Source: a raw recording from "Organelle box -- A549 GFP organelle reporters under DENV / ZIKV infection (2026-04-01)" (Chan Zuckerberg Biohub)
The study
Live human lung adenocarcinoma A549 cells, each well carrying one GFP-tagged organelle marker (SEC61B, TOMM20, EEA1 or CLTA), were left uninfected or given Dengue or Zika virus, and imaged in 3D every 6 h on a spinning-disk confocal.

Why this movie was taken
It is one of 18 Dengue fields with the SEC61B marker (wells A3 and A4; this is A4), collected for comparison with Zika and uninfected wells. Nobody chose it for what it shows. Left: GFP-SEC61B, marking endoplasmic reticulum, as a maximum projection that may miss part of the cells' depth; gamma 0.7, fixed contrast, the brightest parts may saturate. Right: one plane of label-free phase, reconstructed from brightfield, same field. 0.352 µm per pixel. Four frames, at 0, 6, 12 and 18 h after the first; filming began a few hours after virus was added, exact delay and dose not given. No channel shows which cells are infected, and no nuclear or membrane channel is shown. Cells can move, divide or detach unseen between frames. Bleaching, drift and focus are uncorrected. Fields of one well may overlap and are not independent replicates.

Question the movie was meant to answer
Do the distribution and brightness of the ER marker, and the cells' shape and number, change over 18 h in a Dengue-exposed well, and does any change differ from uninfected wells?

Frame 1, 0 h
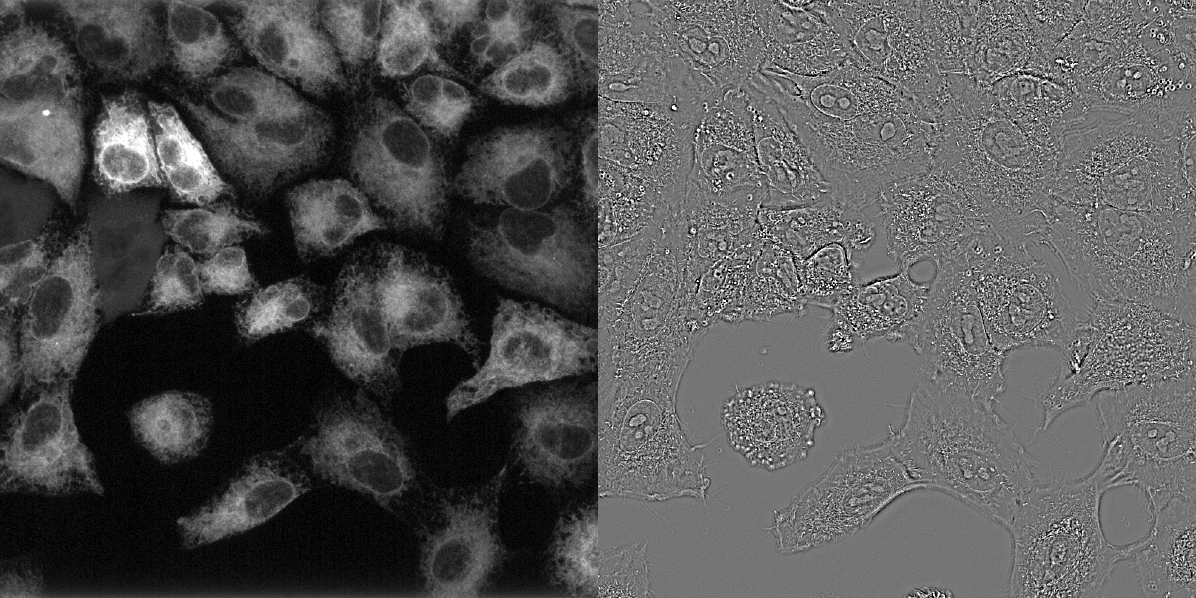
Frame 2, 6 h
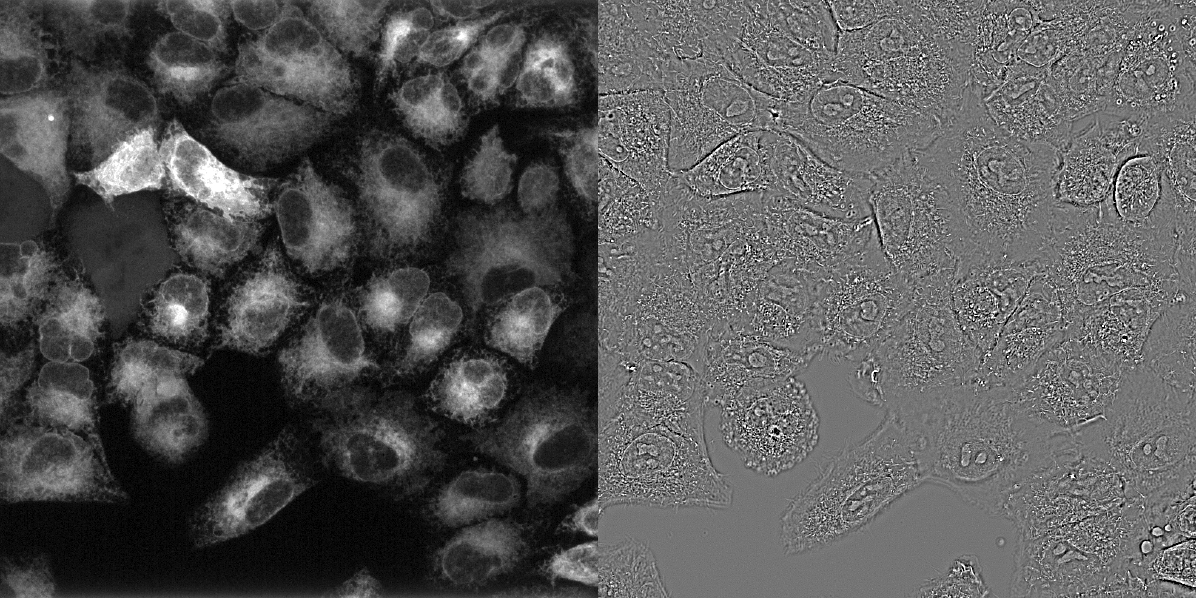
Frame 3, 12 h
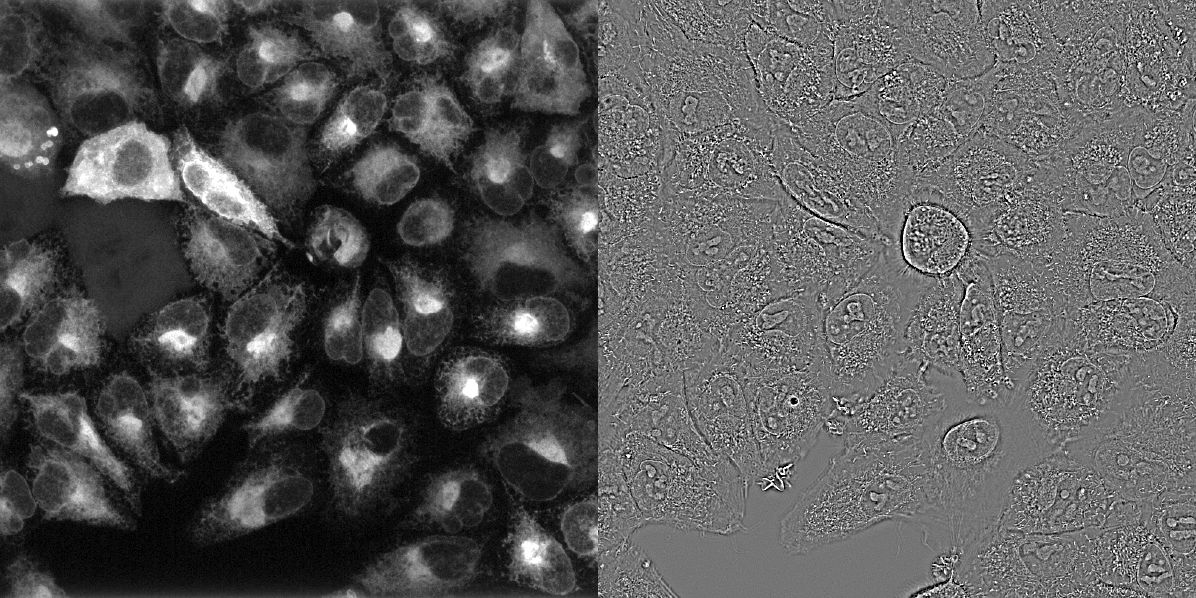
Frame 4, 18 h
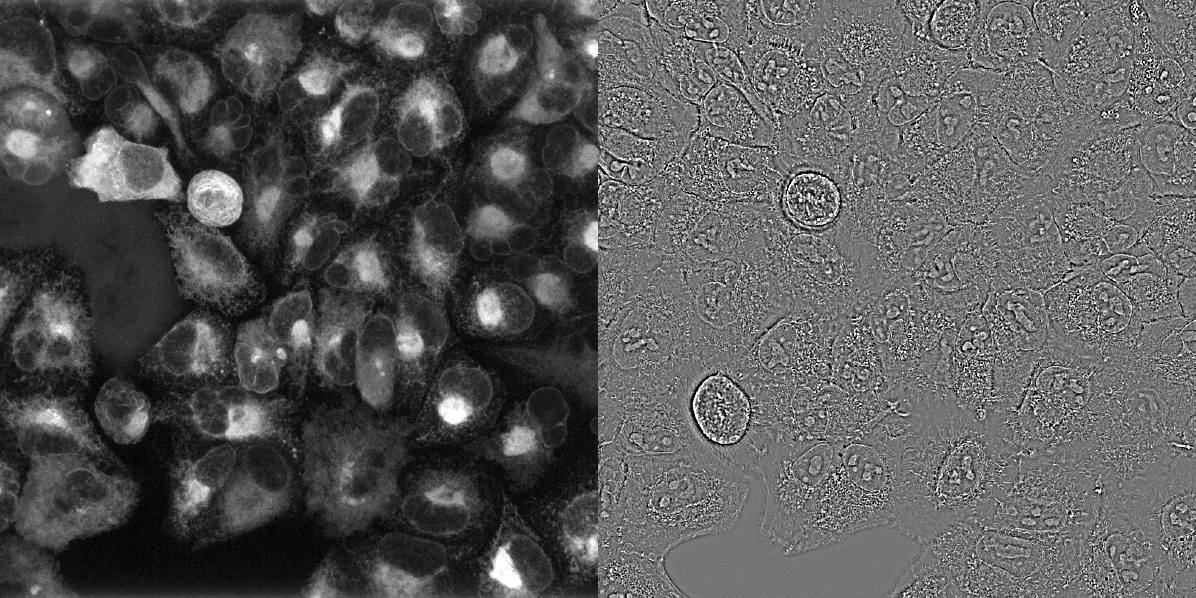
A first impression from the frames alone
Steady patch count may hide turnover: neighbouring cells may loosen or lose their ER masses while others gain them. Seen: at 12 h each of three neighbours has a dense SEC61B mass against one nuclear side. At 18 h, at nearly the same places, one cell has a looser, streaky band beside its nucleus, one has even signal with a few bright fragments and a lobed nucleus, and one elongated cell has diffuse signal with specks. The patch count stays about 33. Inference: if these are the same cells, the masses are not a one-way end state, and the plateau could be gain balanced by loss (dispersal, mitotic disassembly, ER degradation or late cell failure). Identity across 6 h is likely for the elongated cell, plausible for the small one, and weak for the middle one, whose nucleus looks different.

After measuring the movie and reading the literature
Some dengue-well ER clumps fade while neighbours' persist
In three fields of dengue-exposed cells, 7 of 17 hand-picked tracked cells lost most of a dense clump of endoplasmic reticulum marker beside the nucleus within six hours while still attached, and 8 kept theirs; whether the clump truly dispersed, flattened out of the projection or lost marker is untested.

The cause is untested here: there is no z-stack, no infection or death marker, and 6 h pass between frames. The one indirect test of freed marker, nuclear darkness, came out mixed.

Flaviviruses gather ER into a dense mass beside the nucleus; PMC10754076 filmed this for Zika and shows the same arrangement for dengue. In the three Dengue fields opened, such masses accumulate; in the main movie they number 10, 22, 46, 56 over the four frames against 8, 5, 8, 8 in one uninfected field. The growth slows, but the reader's steady 33 is not reproduced.

Does a mass, once made, stay? Of the reader's three neighbours, one lost its mass, one loosened it, and one cannot be followed. Of 17 cells tracked by hand in three fields, 7 lost most of the bright share, 2 did not, and 8 stayed. They were picked by eye, so 7 of 17 is not a rate. In an unpicked test, 6 of 99 detections at 12 h had less than half their contrast nearby at 18 h, three of the hand-tracked cells among them. Two of 10 weak peaks in uninfected fields fell as far, so this contrast loss alone is not dengue-specific.

The best case, in a second field of the same well, runs over three frames beside a neighbour that kept its mass. Its bright share went 0.60, 0.41, 0.05 while the cell stayed flat and attached. It also spread by half, lost over a third of its projected signal, and its nuclear signal rose x1.82 from 12 to 18 h.

The pattern seen is therefore loss of a bright projected mass in some cells while neighbours keep theirs. That excludes bleaching and field-wide focus as the main cause. It does not separate true dispersal from flattening, which a maximum projection would show as a fading mass, or from loss of marker. Four of 7 lost cells spread; the three that did not also lost signal. Nuclear signal rose in three of seven lost cells and hardly in six persisting ones, so some GFP may have come free, or ER may lie over the nucleus.

I put real dispersal of a mature mass, with turnover contributing to the count, at 40%. In the passages read, the nearest papers describe formation, growth and merging of these compartments; I found no loss of the central one, but only parts were read. The existing z-stacks would test flattening first. Frames every 10-15 min, then staining the same cells for NS3 or dsRNA and cleaved caspase, would test the rest.

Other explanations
Rough weights; several can act together.
1. Flattening plus maximum projection, about 35% as the main cause: area rose x1.3-1.8 in four of the 7 lost cells. For: a tall mass that spreads loses projected peak. Against: three lost it at area x0.92-0.97, but those also lost 17-32% of projected signal.
2. Marker loss, degradation or GFP freed from the membrane, about 25%: projected signal fell in 5 of 7 lost cells (x0.68-0.83), rose in 2 (x1.17, 1.40). Nuclear signal rose x2.05, 1.82, 1.28 in three lost cells, none above x1.04 in six persisting. Nuclei still look darker than cytoplasm (ratio 0.23-0.65 in seven cells), so GFP is not fully free; ER above the nucleus would give the same rise.
3. Wrong identity, about 15% for the set: real for the middle cell, low for the DENV2_1 cell.
4. Early cell failure, about 15%: possible for the fragment-bearing cell; clear cases do not round up, but membrane integrity was not tested.
5. Division between frames, about 5%: no daughter pairs or rounding seen. The DENV2_1 nucleus looks different between 6 and 12 h, two nuclei or lobes at 12 and 18 h.
6. Bleaching, field-wide focus, saturation, below 5%: persisting masses in the same frames do not fall.

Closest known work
Nearest: PMC10754076 (opened in parts). Zika, and dengue in a supplementary figure, concentrate ER into perinuclear main replication compartments; live imaging at about 16-28 h shows growth, merging and convergence, and calls the perinuclear compartment perhaps mature. Same: place and rise of the masses. It also says most small compartments disappear as central ones form. Left as new: possible loss of the central mass itself, not found in the passages read.
PMC9640912 (opened in parts): DENV reporter, 20 min frames for 20 h; perinuclear ER signal rises; no mass loss in the passages read. PMC3366941 (opened in parts): ER enlarged at 12 h after DENV, fixed cells. PMC5915449 (opened in parts): Zika factories perinuclear, DENV-2 distributed evenly through the cytoplasm even at 48 h in Vero cells; fixed, viral label, not ER. PMC7708840 (abstract only): dense central ER matrix in Zika.

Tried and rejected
Fixed-threshold patch count: 14-33 patches in uninfected fields at 18 h depending on the cut, so replaced by a scale-matched count. Phase cross-correlation gave nonsense shifts. Texture fell in most lost-mass cells but not all (0.159 to 0.164 in one), so loss of network texture is not claimed as general. Uninfected nucleus spot misplaced, discarded. The dark-nucleus argument of the first draft was weakened by a check: nuclear signal rose in three of seven lost cells. The systematic count with a 25 px radius gave 25 of 99 below half, but movement inflates it; the 35 px figure (6 of 99) is used. Below 0.65 at 35 px: 25 of 99 in Dengue and 4 of 10 in uninfected, so that looser cut does not separate the conditions. Searches for reversal or dispersal found none.

